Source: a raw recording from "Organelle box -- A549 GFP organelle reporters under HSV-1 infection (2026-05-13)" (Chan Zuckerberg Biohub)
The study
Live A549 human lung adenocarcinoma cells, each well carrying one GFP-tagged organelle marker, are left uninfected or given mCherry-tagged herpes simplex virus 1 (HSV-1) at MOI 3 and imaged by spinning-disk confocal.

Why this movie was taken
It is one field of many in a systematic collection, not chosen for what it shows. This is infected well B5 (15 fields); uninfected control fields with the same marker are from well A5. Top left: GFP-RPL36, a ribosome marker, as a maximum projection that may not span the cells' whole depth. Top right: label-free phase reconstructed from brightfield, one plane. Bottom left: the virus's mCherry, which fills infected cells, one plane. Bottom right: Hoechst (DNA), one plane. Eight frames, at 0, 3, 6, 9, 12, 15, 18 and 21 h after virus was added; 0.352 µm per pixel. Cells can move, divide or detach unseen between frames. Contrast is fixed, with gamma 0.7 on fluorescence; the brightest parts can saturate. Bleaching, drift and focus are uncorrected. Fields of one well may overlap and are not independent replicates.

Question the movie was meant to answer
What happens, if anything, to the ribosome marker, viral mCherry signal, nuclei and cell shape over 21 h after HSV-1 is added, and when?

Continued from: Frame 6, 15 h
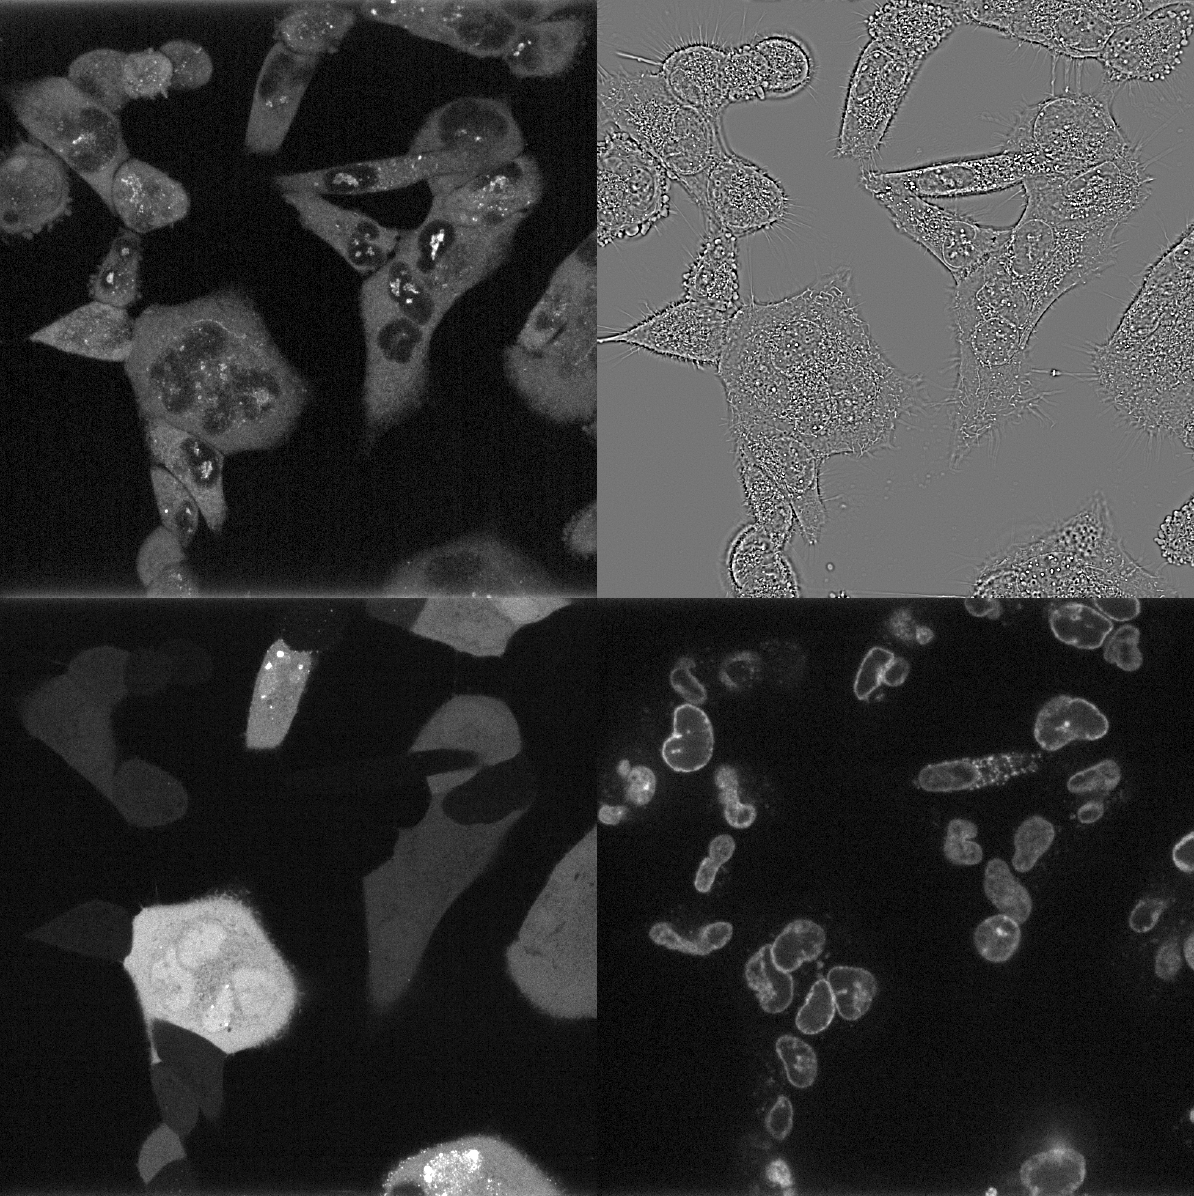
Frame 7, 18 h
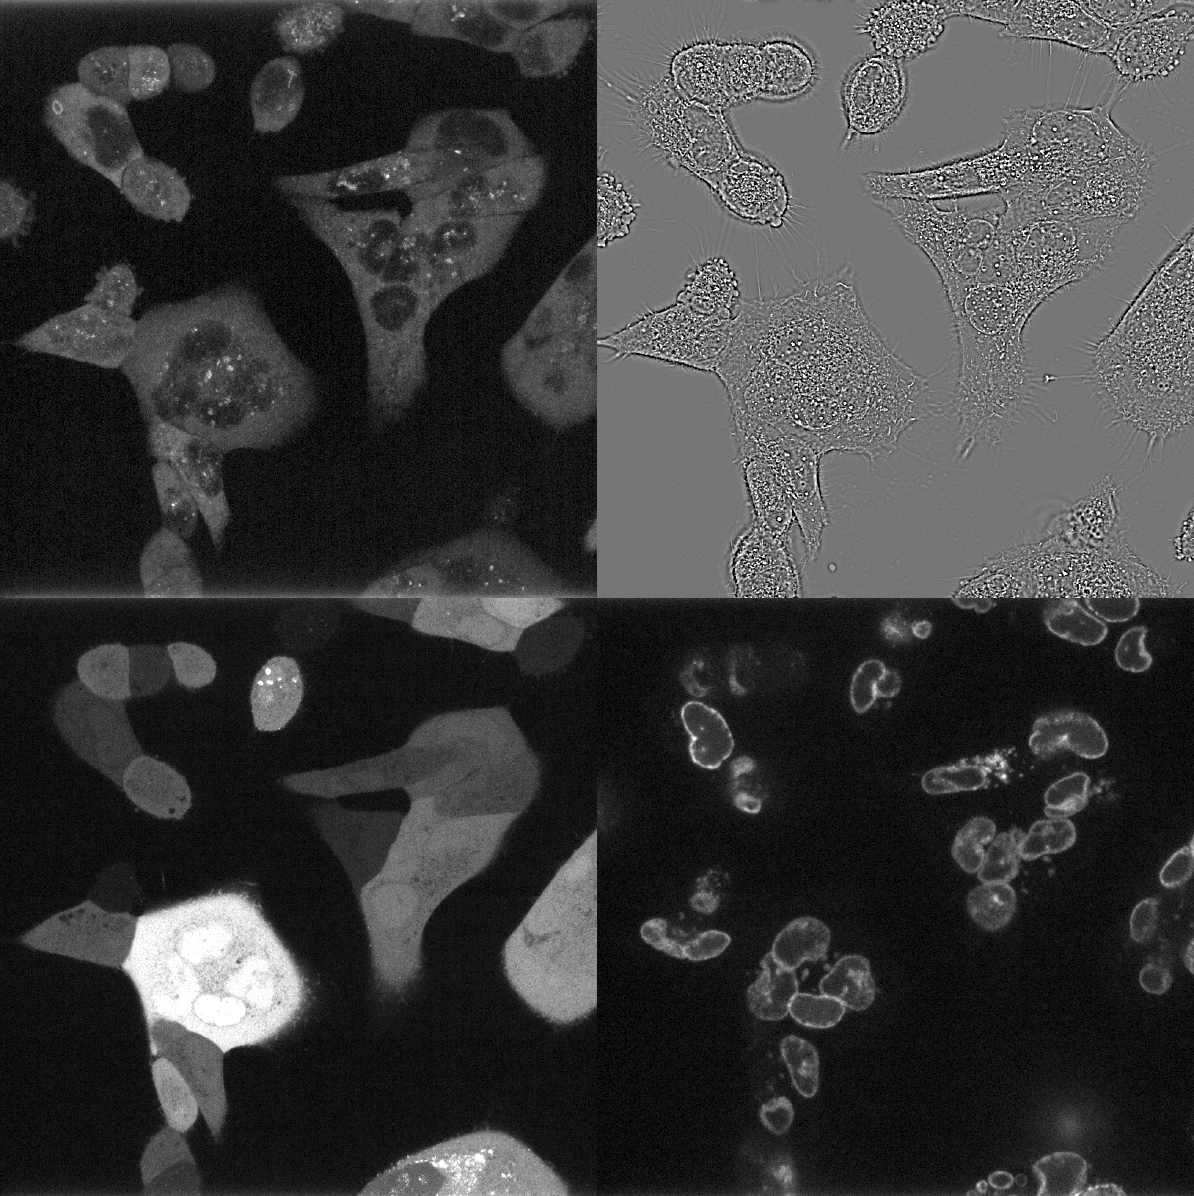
HSV-1 gene expression has now reached nearly every cell in view, and ribosome production sites are failing across the group. The granular cell, barely above background at 15 h, fills with mCherry as its nucleus gains a clear Hoechst rim, so its earlier negativity reflected a late or slow infection rather than resistance. The upper-right positive cell rises only by about a fifth, while the granular cell and the neighbour beside it climb to roughly 60–75% of its level. Visible mCherry steps still separate the three, so they are probably distinct cells at different stages. The triangular neighbour likewise keeps a sharp mCherry step against the newer syncytium, so touching does not guarantee fusion.

In the upper-left chain, by contrast, a dim rounded cell and the larger spread cell now have the same mCherry although they differed twofold at 15 h, a first sign that they may have joined.

The newer syncytium has roughly doubled its mCherry, and its compact nucleoli have broken into weak RPL36 spots within 3 h; those of the cells below the older syncytium also fade. Some spots may be new sites rather than nucleolar fragments, because HSV-1 gathers ribosomal proteins into virus-induced nuclear chaperone domains in other cells (PMC12204162). Cytoplasmic RPL36 persists, so ribosomal material remains where viral mRNA is translated.

The puncta-bearing cell has rounded while both syncytia stay spread, so high expression alone does not set detachment.

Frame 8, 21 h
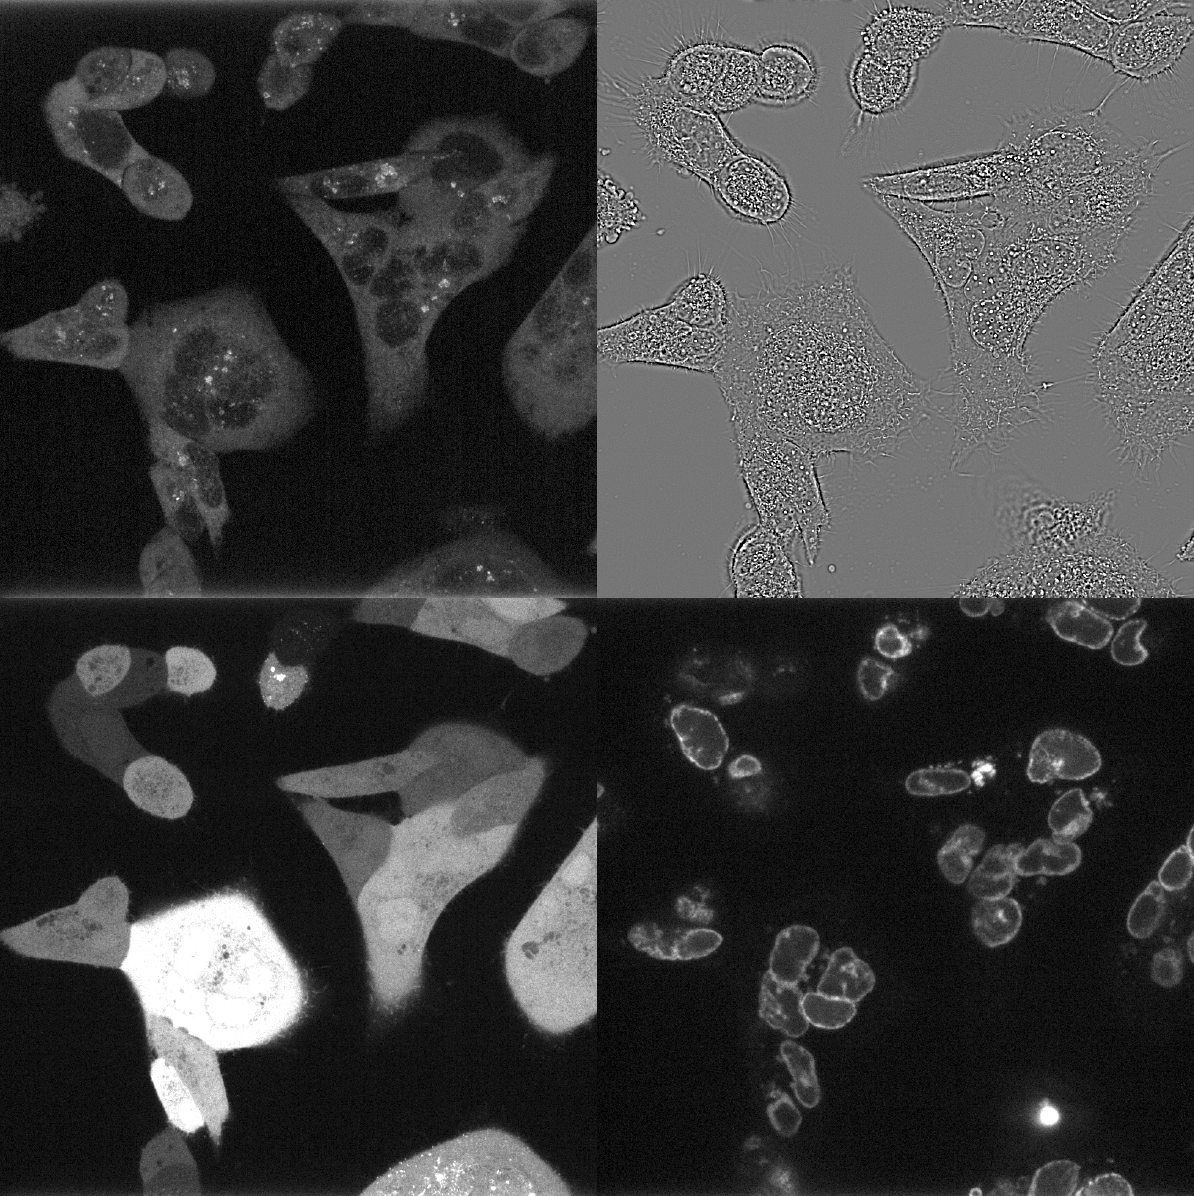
Infection is now late-stage: most cells go on accumulating viral mCherry while more of them merge. Beside the older syncytium, a small, nearly dark cell and its triangular neighbour now share one mCherry level; the step between them has gone. In the upper-left chain, the two cells whose mCherry already matched at 18 h are now visibly continuous in both mCherry and RPL36 around the rounded cell lying between them. Two cytoplasmic proteins shared across one body make fusion the likely cause.

Fusion remains selective. The granular cell and its neighbour have overtaken the upper-right cell, whose mCherry has stopped rising, and sharp steps remain where they meet. The older syncytium also keeps its borders with brightening neighbours.

Ribosome production sites have not recovered; RPL36 remains in scattered spots with persistent cytoplasmic label, and nuclei stay rimmed. Most cells remain attached. A compact, intensely Hoechst-stained body near the lower syncytium is probably a dying cell's nucleus, blurred out of focus at 18 h. It is mCherry-negative and a similar body appears in an uninfected field, so viral killing is unproven.

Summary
Uninfected cells assemble ribosomal subunits in nucleoli and export them for translation. HSV-1 needs that cytoplasmic machinery but takes over the nucleus that supplies it. From 0 to 3 h, cells crawled and kept compact, RPL36-filled nucleoli. By 6 h they were retracting, before any reporter signal; uninfected fields kept spreading, so infection is the likely cause. Viral mCherry first appeared at 9 h in about four cells, reached about ten by 12 h and nearly all in view by 18 h. The first Hoechst rims appeared at 9 h in mCherry-positive cells and became strong at 12 h, probably where viral replication compartments displaced host chromatin. RPL36 was dispersed in the first apparent syncytium by 12 h, then left nucleoli elsewhere, mostly between 15 and 21 h. Some late spots may be virus-induced chaperone domains that gather ribosomal proteins (PMC12204162), rather than nucleolar remnants. Cell fusion probably began by 9 h and enlarged syncytia from 12 h. Cytoplasmic RPL36 remained, but neither ribosome activity nor protein synthesis was measured. Most cells remained attached at 21 h, some rounded and others in spread syncytia.

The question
This movie answers most of it, with the A5 controls. Nucleoli are bright and compact at 0–6 h, unevenly disrupted at 12–15 h and reduced to scattered spots at 21 h; in three control fields they stay compact throughout. mCherry rises from 9 h, at different times in different cells, and never in controls. Nuclear rims begin at 9 h, are strong from 12 h and widespread by 18–21 h; most control nuclei show none. Cell cover rises from 64% to 72% by 3 h, falls to 57% at 6 h and 36% at 21 h. Two other infected fields also retract at 6 h, while control cover grows from 34–48% to at least 80%. Infection therefore explains the late changes and probably the 6 h retraction, though each condition is one well and fields are not independent. Cytoplasmic RPL36 dims by about 40% here and 15–24% in controls, so bleaching or other non-viral effects account for part; focus and cell thickness prevent reading the rest as ribosome loss.

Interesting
1. Fusion is selective. Four nuclei share one mCherry-filled cytoplasm at 15 h, yet sharp mCherry steps separate touching cells at 21 h. Contact alone may be insufficient; receptor or glycoprotein levels might decide. Viral gB, gD and gH/gL are enough to fuse cells in other work, and fusion differs between strains (PMC10892784). Fusion is fairly certain here, its cause is not. Test with membrane dyes, mixed differently labelled cells and glycoprotein-blocking antibodies.

2. Chromatin margination and nucleolar breakdown can separate: one cell had strong rims but bright nucleoli at 12 h, losing them by 15 h. They may follow different viral steps. Confidence is moderate, because Hoechst is one plane and RPL36 a projection. Test with frequent 3D imaging of replication compartments, a second nucleolar marker and a viral polymerase inhibitor.

3. The granular cell's Hoechst specks trail from its nucleus at 6–15 h, gather at 18 h and form a compact cluster beside it by 21 h, as its mCherry rises from a trace at 15 h. Infection may reposition dye- or DNA-containing vesicles, but fainter specks also occur in control cells and this is one unusual cell, so confidence is low. Test with lysosome and DNA labels in infected and control cells.

